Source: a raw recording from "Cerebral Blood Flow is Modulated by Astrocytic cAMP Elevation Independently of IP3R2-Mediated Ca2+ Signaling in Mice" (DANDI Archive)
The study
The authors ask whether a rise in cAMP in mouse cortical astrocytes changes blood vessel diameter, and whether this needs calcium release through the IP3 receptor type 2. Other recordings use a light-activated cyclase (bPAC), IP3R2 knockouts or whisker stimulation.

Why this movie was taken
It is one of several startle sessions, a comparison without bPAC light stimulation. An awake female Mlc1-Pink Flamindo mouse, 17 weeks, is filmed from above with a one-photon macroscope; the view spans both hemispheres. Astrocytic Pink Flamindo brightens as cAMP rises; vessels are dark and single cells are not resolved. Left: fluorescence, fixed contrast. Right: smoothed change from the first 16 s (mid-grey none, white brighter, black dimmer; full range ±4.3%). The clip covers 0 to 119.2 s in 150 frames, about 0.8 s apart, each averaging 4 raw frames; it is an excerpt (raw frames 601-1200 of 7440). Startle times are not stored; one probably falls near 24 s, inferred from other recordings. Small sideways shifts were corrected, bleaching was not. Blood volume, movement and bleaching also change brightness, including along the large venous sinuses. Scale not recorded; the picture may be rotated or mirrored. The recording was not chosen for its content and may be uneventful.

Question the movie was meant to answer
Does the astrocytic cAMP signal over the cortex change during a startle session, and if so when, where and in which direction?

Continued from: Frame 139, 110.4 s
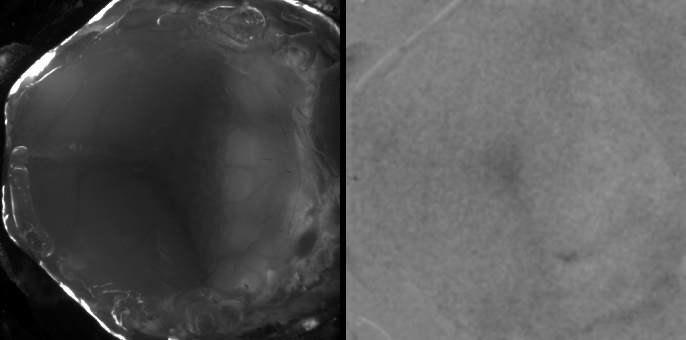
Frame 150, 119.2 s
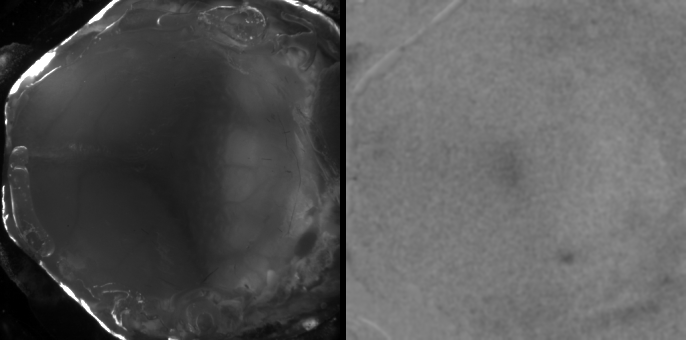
The tissue has settled close to its starting state, while the venous sinuses have not. The tissue behind the transverse sinuses, probably cerebellum, touches baseline near 112 s and then hovers 0 to 0.2% above it to the end, 96 s after the jolt. That is within its resting fluctuation, so its gain is essentially over. It still looks faintly pale only because the cortex around it is slightly darker.

The darkening along one transverse arm is gone by 113.6 s, so it was a passing venous fluctuation. The confluence and marginal spot stay dim, by about 0.7% and 0.5%, and only flicker, which fits fuller sinuses or a changed brain position.

Cortex ends 0 to 0.2% below baseline, which bleaching or blood could explain. Across this clip it showed one weak, even gain of 0.2 to 0.4% from about 48 to 78 s, well after the jolt, and the tissue behind the sinuses a larger one of up to about 1.45%. Both have the slow course expected of a noradrenergic cAMP response. Their shared ripples with the sinuses also fit a prolonged fall in tissue blood, so without a blood-volume measure or a stored startle time neither is proven to be cAMP.

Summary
Astrocytes tile the cortex and wrap its vessels. In other work, noradrenaline raises astrocytic cAMP over tens of seconds if its release is prolonged, and air-puff startle raised calcium without detectable cAMP (PMC6981284); movement and blood flow change faster. Here three processes with different speeds separated. Brief jolts at 9.6, 18.4 and 23.2 s, probably body movements, brightened the sinus confluence and transverse stretches within one step. The last is probably the startle, since four other mice jolt at 23 to 24 s. It grew until 26.4 s, with cortex between vessels about 1% brighter, and collapsed by 28.8 s, probably through blood displacement, brain movement or defocus. Slower venous brightening followed, from 15 to 22 s and again from about 30 to 40 s, strongest at 31 to 33 s; better-oxygenated draining blood is a plausible cause. Last came a slow tissue gain. Behind the transverse sinuses, probably in cerebellum, tissue dipped just below baseline at 29.6 s, rose from about 36 s, held 1.2 to 1.45% from 49 to 78 s and declined unevenly to baseline by about 112 s. Both cortical hemispheres gained only 0.2 to 0.4%, from about 48 to 78 s, and ended neutral to slightly dark.

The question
Yes, the signal over the cortex changes, but whether cAMP does is only partly answered. The fast change, upward from 23.2 s to about 28 s, was strongest beside the sinuses and collapsed with them, so it is movement or blood. The slow change was also upward: weak and even over both hemispheres, about 0.4% at its peak near 60 s and gone by about 81 s, and three to five times larger behind the sinuses. Its course suits a slow cAMP rise. But its small ripples over the cortex match those of the midline sinus, so less tissue blood could explain some or all of it, and the larger gain is probably not in cortex. The bright surround of the window changed by only about 0.1% meanwhile, so lamp drift does not explain it. Without a blood-volume measure, or a stored startle time, the cortical gain cannot be assigned to astrocytes or firmly to the stimulus.

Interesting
1. Tissue behind the transverse sinuses brightened for over a minute, several times more than cortex, although the brighter hemisphere is nearly as fluorescent. Four other mice show a posterior gain larger than the cortical one after the same time. Bergmann glia may raise cAMP more than cortical astrocytes do. Confidence is moderate that the regional difference is real, low to moderate that it is cAMP. Test with simultaneous haemoglobin imaging, a cAMP-insensitive sensor, β-receptor blockade and histology to confirm the region.

2. The connected sinuses brightened as one three-armed system at 24 to 28 s. In other awake mice most dural vessels constrict during locomotion (PMC4181491), and haemoglobin falls early in large draining and meningeal veins (PMC11931294). I am confident the change is not mainly cAMP, but unsure whether blood, brain movement or defocus dominates. Test with intracranial pressure, a body camera and a labelled plasma marker.

3. Sharp venous trees brightened again after movement, more strongly after the larger disturbance, peaking about 8 to 9 s after the 23.2 s jolt. This could be oxygenated blood draining from dilated tissue vessels, with size following arousal or effort. Confidence is moderate that it is vascular, low on mechanism. Test with multi-wavelength oximetry and vein diameter measurements across many graded movements.

